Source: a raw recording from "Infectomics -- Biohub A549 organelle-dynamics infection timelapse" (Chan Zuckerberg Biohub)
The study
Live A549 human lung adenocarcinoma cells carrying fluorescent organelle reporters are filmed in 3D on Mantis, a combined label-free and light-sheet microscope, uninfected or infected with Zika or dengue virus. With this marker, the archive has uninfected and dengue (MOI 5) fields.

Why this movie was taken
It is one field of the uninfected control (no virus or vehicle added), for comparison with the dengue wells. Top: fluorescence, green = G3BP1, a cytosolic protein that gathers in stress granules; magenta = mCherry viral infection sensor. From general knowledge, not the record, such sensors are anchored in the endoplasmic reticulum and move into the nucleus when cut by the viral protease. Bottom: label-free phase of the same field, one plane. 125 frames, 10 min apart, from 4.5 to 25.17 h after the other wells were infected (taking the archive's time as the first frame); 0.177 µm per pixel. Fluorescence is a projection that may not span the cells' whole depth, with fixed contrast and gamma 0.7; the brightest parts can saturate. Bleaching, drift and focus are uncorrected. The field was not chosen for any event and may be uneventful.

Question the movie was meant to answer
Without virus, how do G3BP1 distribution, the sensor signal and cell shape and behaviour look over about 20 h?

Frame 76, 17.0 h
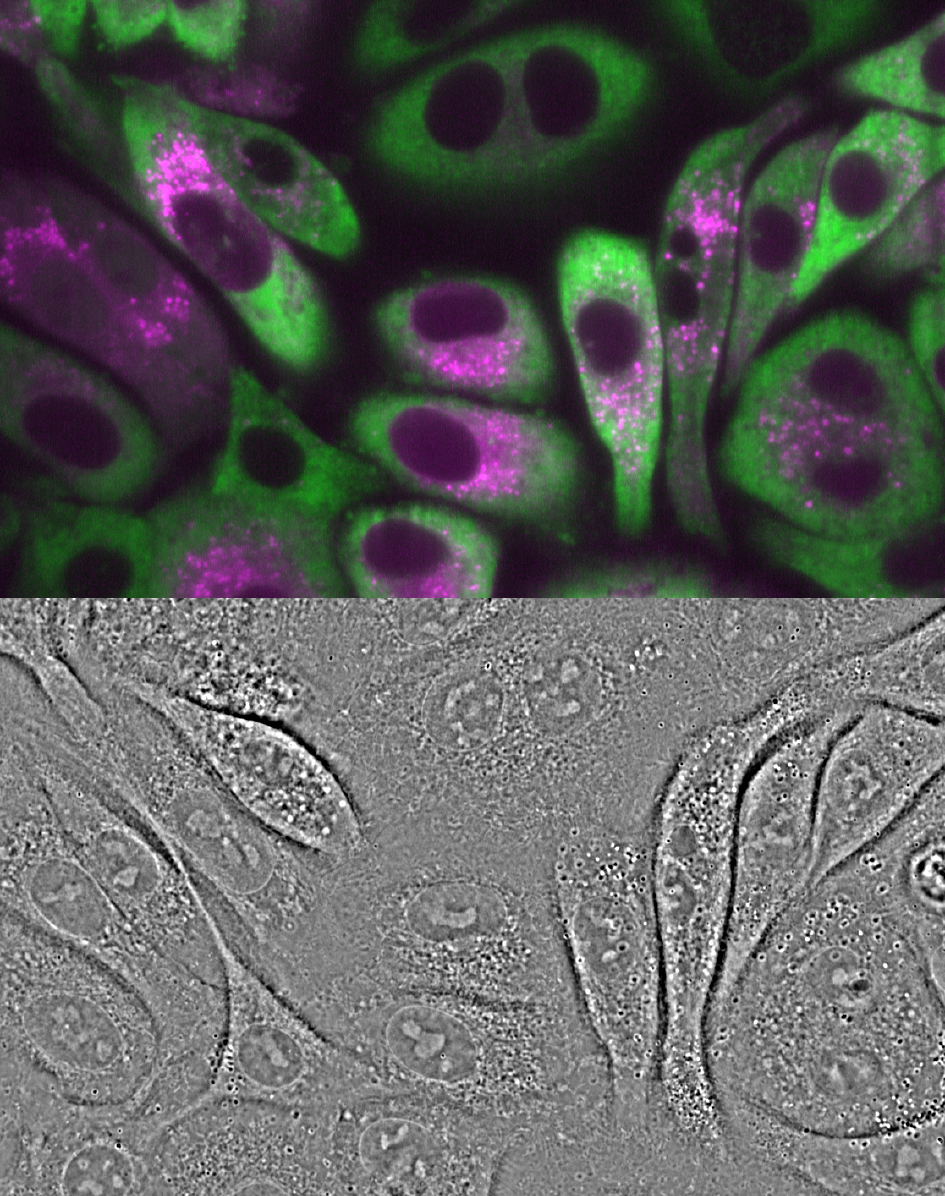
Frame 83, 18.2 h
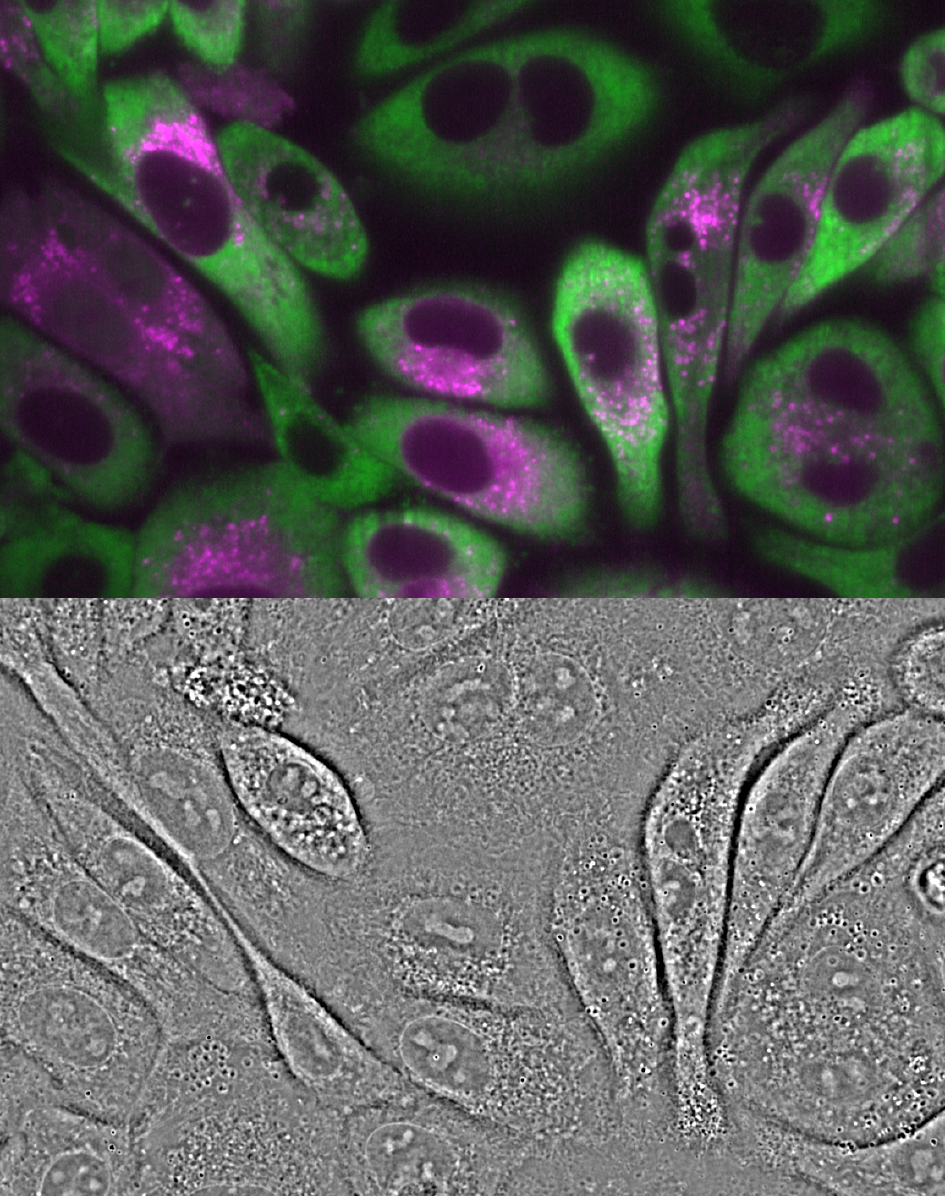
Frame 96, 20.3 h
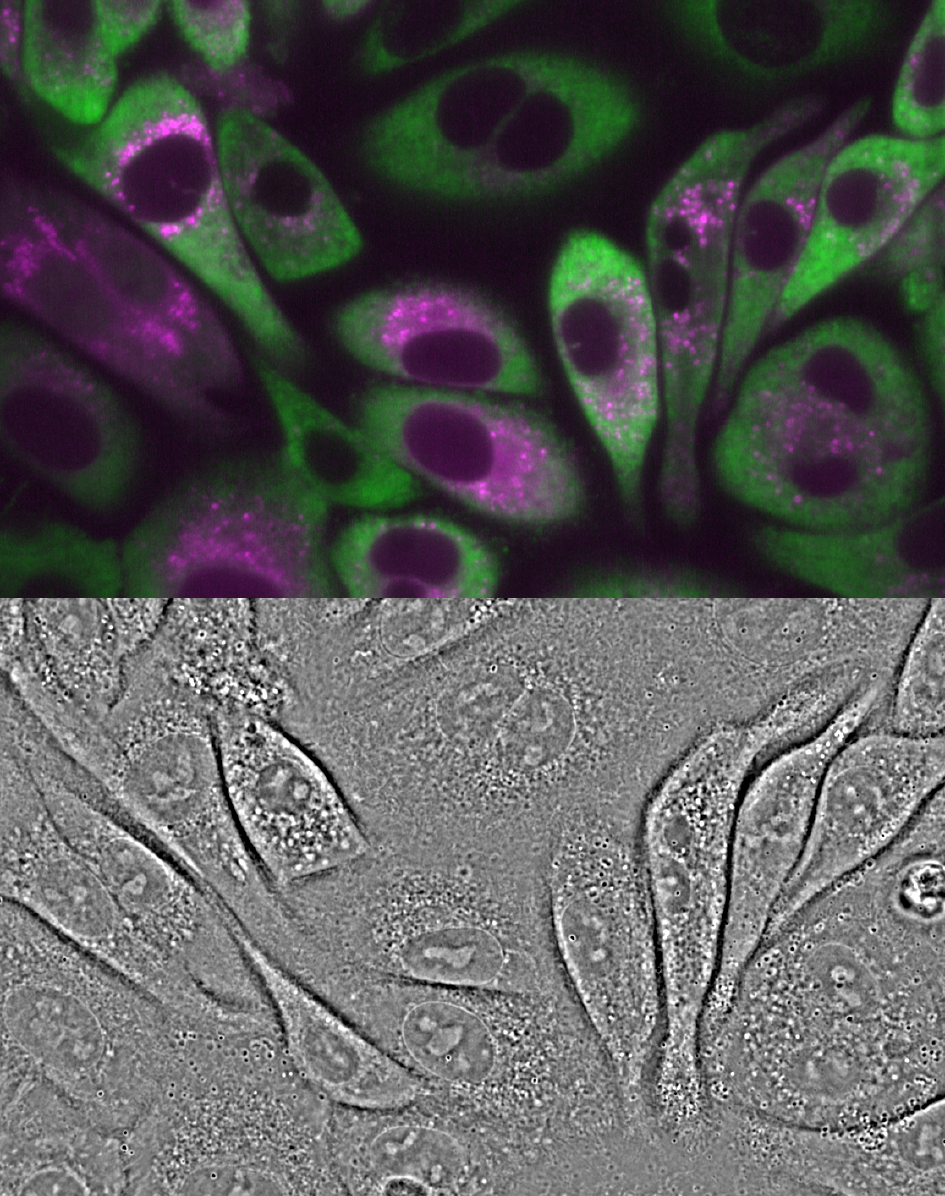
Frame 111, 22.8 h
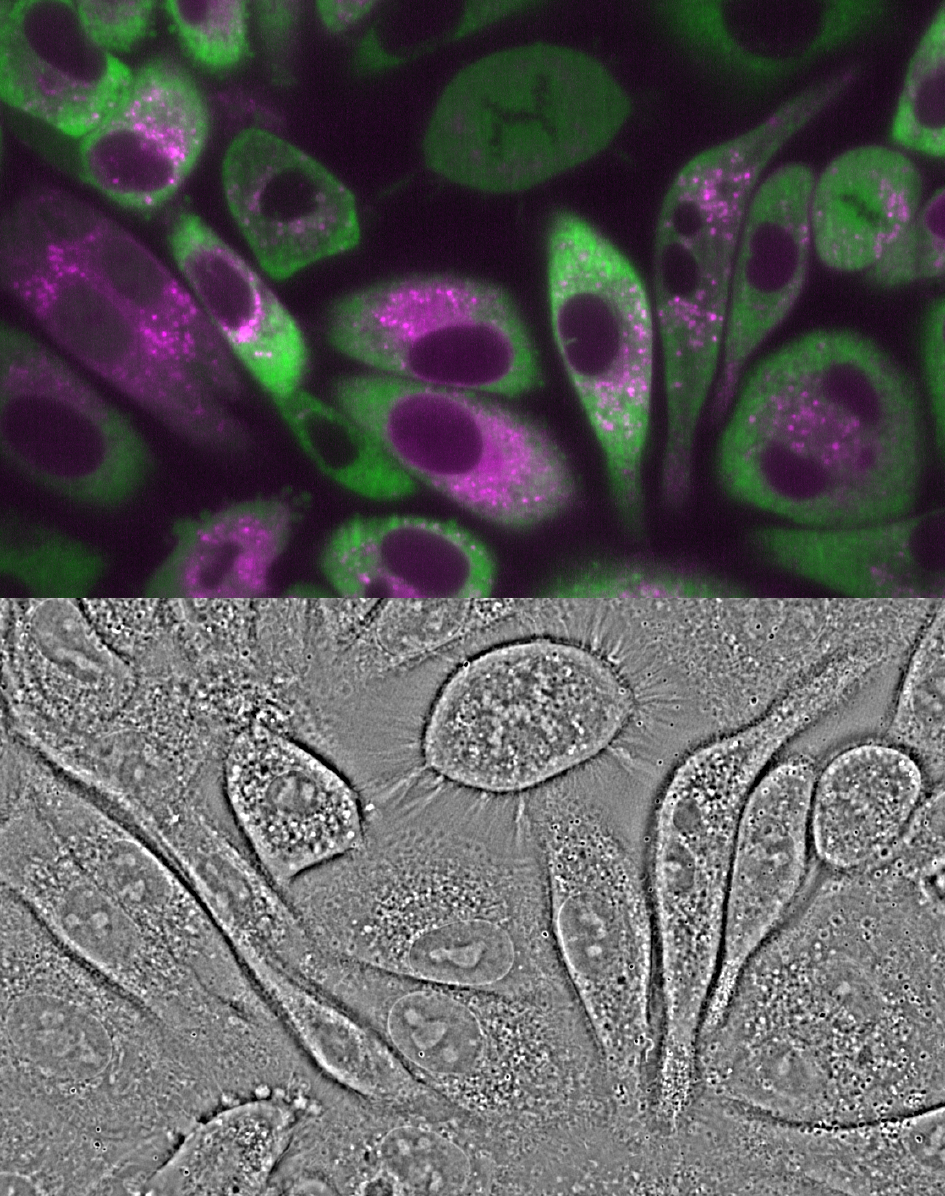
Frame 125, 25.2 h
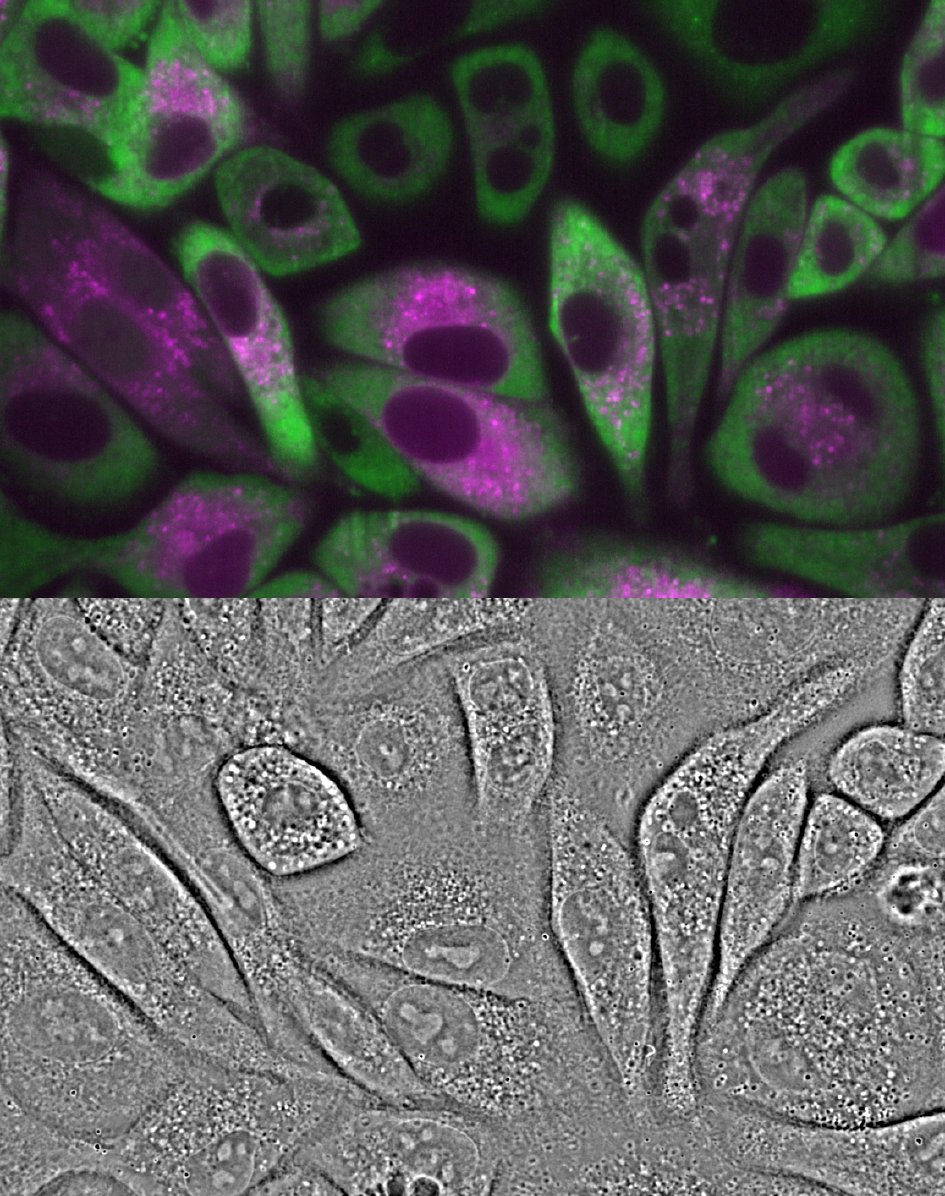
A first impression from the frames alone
Two interphase nuclei merge into one branched plate, four chromosome masses separate, but only three cells form. Seen: the binucleate cell rounds at 22.2 h, holds one branched G3BP1-excluding plate to 22.8 h, shows four separate masses at 23.0 h, and spreads as three bodies by about 23.7 h. The middle body keeps at least two nuclear areas. Known: tetraploid cells can build multipolar spindles from extra centrosomes. Inference: a tetrapolar spindle with one failed or unspecified furrow gave uneven chromosome shares and a new binucleate cell. It stayed rounded about 50 min, against about 20 min for a bipolar neighbour. Unlabelled chromosomes can be followed only because the cytosolic marker avoids them, which is useful in itself, and the event needs no virus.

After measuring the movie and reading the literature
Four-way chromosome split makes only three cells
In an uninfected dish, one lung cancer cell with two nuclei pulled its chromosomes into four groups but was seen to form only three cells, the middle one keeping two large nuclei and what looks like a small extra one.

What could not be tested comes first. The depth stack and labels for DNA, spindle, centrosomes and furrow were not available, frames are 10 minutes apart, and this is one cell. Cause and chromosome content are therefore inferred.

What is seen is clear. In an uninfected A549 field, a binucleate cell enters mitosis at about 22.0 h, when cytosolic G3BP1 enters both nuclei. They do not fuse; their chromosomes gather in one shared plate, visible because the marker avoids it. By 22.5-22.8 h the plate is an H, the shape expected of four poles (established knowledge), though whether its arms join depends on threshold. At 23.0 h four C-shaped masses have parted. Ten minutes later there are three bodies. The middle one keeps two masses, and at the end it has two large nuclei, a micronucleus-like body and an outline about 1.45 times that of each sister.

The first reader's account needs correcting. Three bodies exist at 23.17 h, not 23.7 h. The four masses are nearly equal in plane (15.1-18.2 µm²), so uneven sharing between poles is not shown. A failed furrow is not shown either: none was seen to start. The uncut pair was the closest, 7.4 µm against 14.0-14.7 µm, but that distance may be cause or result, and bipolar cells were not measured for comparison. The long mitosis holds against two neighbours in the movie (50-70 against 10-30 min); one bipolar cell elsewhere took about 30-50 min, so it is a modest difference.

Could the display have made this? A projection or thin section cannot turn one division into four masses and three outlines while a neighbour in the same frames looks bipolar, and the separate phase plane shows the same three bodies. It could hide a tilted membrane in the middle cell or a thin fourth cell, and it makes all areas and distances in-plane values. Gamma was undone for the measurements; saturation is not an issue in this dim cell.

Repeats: 0 of 5 other movies, and 8 of 8 other followed divisions were bipolar. No other binucleate cell was seen to divide, so no rate follows.

The kind of event is known. PMC5355243 already names incomplete multipolar mitosis as a source of binucleate cells; PMC4891019 and PMC2289843 film close relatives. What remains is a clean untreated example and a reminder that multinucleate cells arise in this control without virus. Labelled tubulin and furrow protein over many tetrapolar divisions would test the geometry.

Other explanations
1. A third furrow formed and regressed, or two daughters re-fused, between 23.0 and 23.17 h: not excluded; no notch seen; about 15%.
2. A tilted or flat membrane dividing the middle cell, or a fourth cell above or below the plane: both channels show three outlines to the end, but without the stack this cannot be closed; about 8%.
3. A tripolar division with one mass folded in depth: four separate C shapes and an H rather than a Y argue against; about 4%.
4. Two bipolar spindles in one cytoplasm: the connected plate at frame 111 argues against, but connection depends on threshold; about 5%.
5. Late cut in the middle cell after 25.17 h: unknown.
6. Light damage or marker expression as cause of the long mitosis: two bipolar neighbours under the same light are faster; otherwise untestable.

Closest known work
Nearest: PMC5355243 (opened, passages): live imaging of asbestos-treated human bronchial and mesothelial cells; 'incomplete multipolar mitoses' is one of three named origins of binucleate cells, and a binucleate cell making three daughters is shown. Differs: asbestos, other cells, no double-Y plate geometry in the passages read.
PMC4891019 (opened, passages): LC-HK2 lung cancer and RPE-1 cells with chrysotile; multinucleate cells divide multipolarly and end as fewer cells through fusion. Differs: fibres, re-fusion.
PMC2289843 (opened, passages): H2B-GFP movies; slow multipolar mitoses; a tetrapolar plate gives three nuclei through a tripolar anaphase. Differs: here four masses separate.
PMC6721694 (opened, passages): cites binuclear HeLa cells giving three or four daughters from tri- or tetrapolar spindles.
PMC3208627 (opened, passages): p53 loss and multipolar mitosis of tetraploid cells.
PMC13325660 (abstract only): spontaneous viable multipolar mitosis.
Left as new: one untreated A549 example read without a DNA label, and an untested hint about which pair is left uncut.

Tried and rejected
Two contact-sheet scripts failed on an import and one segmentation on an attribute (its focus numbers stand). A loose nuclear threshold merged the middle cell's nuclei with perinuclear haze; tighter ones separated them in most but not all frames. Suspected extra multipolar divisions in B3_001000, B1_001000 and the dengue field looked bipolar frame by frame. Rejected from the first report: a 55% geometric mechanism, now lowered because it rests on one cell without its control.

